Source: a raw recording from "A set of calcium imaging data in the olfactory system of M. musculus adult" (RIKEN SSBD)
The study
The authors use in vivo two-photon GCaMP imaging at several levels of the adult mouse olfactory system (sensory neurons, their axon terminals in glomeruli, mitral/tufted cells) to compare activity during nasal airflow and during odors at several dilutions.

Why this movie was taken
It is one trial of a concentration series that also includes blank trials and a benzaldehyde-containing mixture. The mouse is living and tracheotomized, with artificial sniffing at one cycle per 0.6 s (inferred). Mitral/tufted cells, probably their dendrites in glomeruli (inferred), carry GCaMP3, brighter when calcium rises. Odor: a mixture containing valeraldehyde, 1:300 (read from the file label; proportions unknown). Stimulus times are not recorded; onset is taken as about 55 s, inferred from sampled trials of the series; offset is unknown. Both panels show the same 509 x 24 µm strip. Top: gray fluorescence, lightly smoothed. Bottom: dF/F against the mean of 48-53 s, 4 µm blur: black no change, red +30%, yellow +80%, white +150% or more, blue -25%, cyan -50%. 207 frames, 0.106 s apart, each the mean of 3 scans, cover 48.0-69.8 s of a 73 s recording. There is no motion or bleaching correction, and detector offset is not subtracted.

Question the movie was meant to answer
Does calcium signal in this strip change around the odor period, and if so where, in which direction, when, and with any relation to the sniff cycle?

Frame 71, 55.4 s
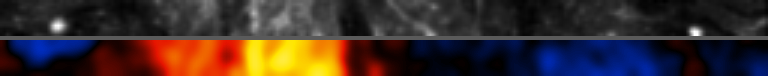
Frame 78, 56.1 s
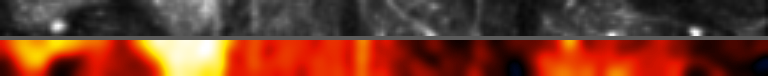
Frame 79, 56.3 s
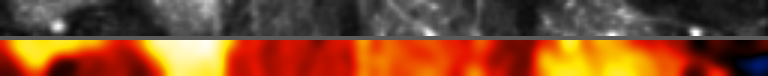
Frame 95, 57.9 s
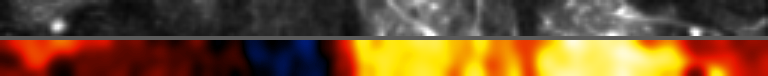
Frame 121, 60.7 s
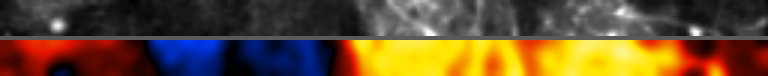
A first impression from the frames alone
Recovery order repeats onset order while response strength inverts. Seen: the first responder leads its neighbour by about 0.1 s at onset, is first to fall to baseline, and is first to recover. At onset the neighbour is stronger (about +125 against +80%), but late the first responder is far stronger (about +140 against +30%). Inference: if the first to respond and adapt is the most odor-sensitive, a simple model with one odorant and block at high concentration predicts that it recovers last as odor clears. The observed order challenges that model. Different mixture components, clearance rates, adaptation kinetics or local coupling between neighbours could account for it.

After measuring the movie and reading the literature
Glomerulus silenced first also returned first, once clearly
In one trial, two neighbouring odor-processing units in a mouse's olfactory bulb fell silent during a strong odor, and the one that had started and stopped first also came back first and more strongly; of the two other odor trials in which a return could be seen, one kept this order and one was a tie.

The decisive tests are missing: no single odorants, no repeats, no sensory-terminal imaging and no dilution series showing which unit is more sensitive. Cause is therefore untested, and everything concerns one pair of glomeruli in one mouse.

Within the main movie the observation holds. The first responder leads by 0.12 s, about one frame, peaks lower, reaches baseline at 57.0 s against 58.1 s, and returns first by all seven fluorescence criteria in a check, by 0.4-1.4 s. Sniff modulation alone gives a tie. Late in the movie it is much larger, dF/F 2.7 against 0.7, and raw fluorescence agrees. Both still grow at the last frame. Light spill, drift and saturation do not explain this, and three-scan averaging is too short to make it.

Across trials the pieces separate. Onset lead and larger early neighbour: 4 of 4 odor trials. First responder silenced first: 3 of 3 stronger trials. First back: 2 of 3 testable trials, with a tie at benzaldehyde mixture 1:300 and no return in valeraldehyde mixture 1:100. Strength inversion: 1 of 4. The blank shows none of the silencing or late response.

The inference that this order challenges a one-odorant block model is not supported, because its premise is unmeasured. The lead, 0.07-0.13 s, is similar in both mixtures and all doses, so it does not mark sensitivity. I cannot call it a fixed sniff-phase property: the blank reverses the baseline phase, and the lead shrinks during odor at 1:8100.

At 1:8100 neither unit is silenced during odor, yet both dip afterwards; the first responder recovers while its neighbour stays down through 69.8 s. Slow return thus need not mean lingering block. My preferred account, at 0.5, is dose-dependent truncation plus a glomerulus-specific post-odor suppression. Against it, the neighbour's response lasts equally long at valeraldehyde 1:300 and 1:100 (2.67, 2.68 s), identity and dose are confounded at 1:8100, and the neighbour recovers sooner after the stronger valeraldehyde trial than after weak benzaldehyde. Mixture components with different kinetics (0.25) and bulbar inhibition (0.12) remain open.

The nearest paper opened, PMC8059884, already reports glomerulus-specific change from sustained to adapting responses as concentration rises. Return order and enlarged washout response are what may be left, but the source paper was unreadable and the search allowance ran out. A useful test is each component alone over a dilution series, with repeats, input imaging and recording well past offset.

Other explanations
1. Different mixture components clearing or binding at different rates, as main cause (0.25). For: mixtures of unknown proportions; G2's return differs between mixtures. Against: nothing measured here. Untested.
2. Bulbar or neighbour inhibition (0.12). For: M/T glomeruli show concentration-dependent suppression, modelled by inhibition (PMC11908152); only M/T signal is imaged here. Against: G2 rises while G1 is strongly active late in Val 1:300, so G1's drive does not silence it; in another preparation M/T suppression was nearly always accompanied by reduced glutamate input (PMC8059884). Untested.
3. One odorant, residual block only (0.07). For: silencing at the two higher doses; no return at 1:100. Against: G2 is suppressed longest at Bz 1:8100, where it was not silenced during odor.
4. Rebound excitation (0.04). For: late response exceeds G1's first peak. Against: it builds as sniff-locked pulses over 4 s, and deep suppression in G2 at Bz 1:8100 gives none.
5. Artefact: spill, drift, focus, saturation, splicing (0.02). Against; frame-to-frame differences show no repeated frame.

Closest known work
Nearest opened: PMC8059884 (passages). Same: M/T glomeruli in mice, sniff-linked transients at low concentration become strongly adapting at higher concentration, differing between glomeruli. Differs: glutamate signal, 4 s odor; passages read give no return order after offset.
PMC11908152 (passages): M/T glomeruli with non-monotonic concentration responses, correlated with sensitivity; described as not rapid adaptation, no recovery order.
PMC4585128 (passages): M/T habituation after 30 s odor recovering over minutes, attributed to sensory neurons; relatively uniform across glomeruli at moderate dose.
PMC6045664 (passages): discusses sodium channel inactivation limiting sensory neuron output at high odor; no recovery order.
PMC7335155 (passages): mixture antagonism in sensory neurons; background to rival 1.
Lecoq et al. 2009 "Peripheral adaptation codes for high odor concentration in glomeruli": close by title, not openable, a lead only.
Left as possibly new: the order of return of two neighbours and the enlarged late response during washout. Two searches aimed at this were refused.

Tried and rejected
Light spill: rejected by pulse lag and separate hump. Drift, focus, saturation: too small. F0 effect on inversion: rejected, raw dF inverts too. General rule that first-on is first-back: not held, tie at Bz 1:300. Fixed sniff-phase lead as a standing property of the pair: dropped from my first draft because the blank reverses it. Faster silencing of both units at the stronger valeraldehyde dose: dropped, since after onset correction only G1 is faster. The first draft used uncorrected boxes; a check aligned fields (shifts -9, -7, +2, 0, 0 px, profile correlation at least 0.989) and the main conclusions stood.

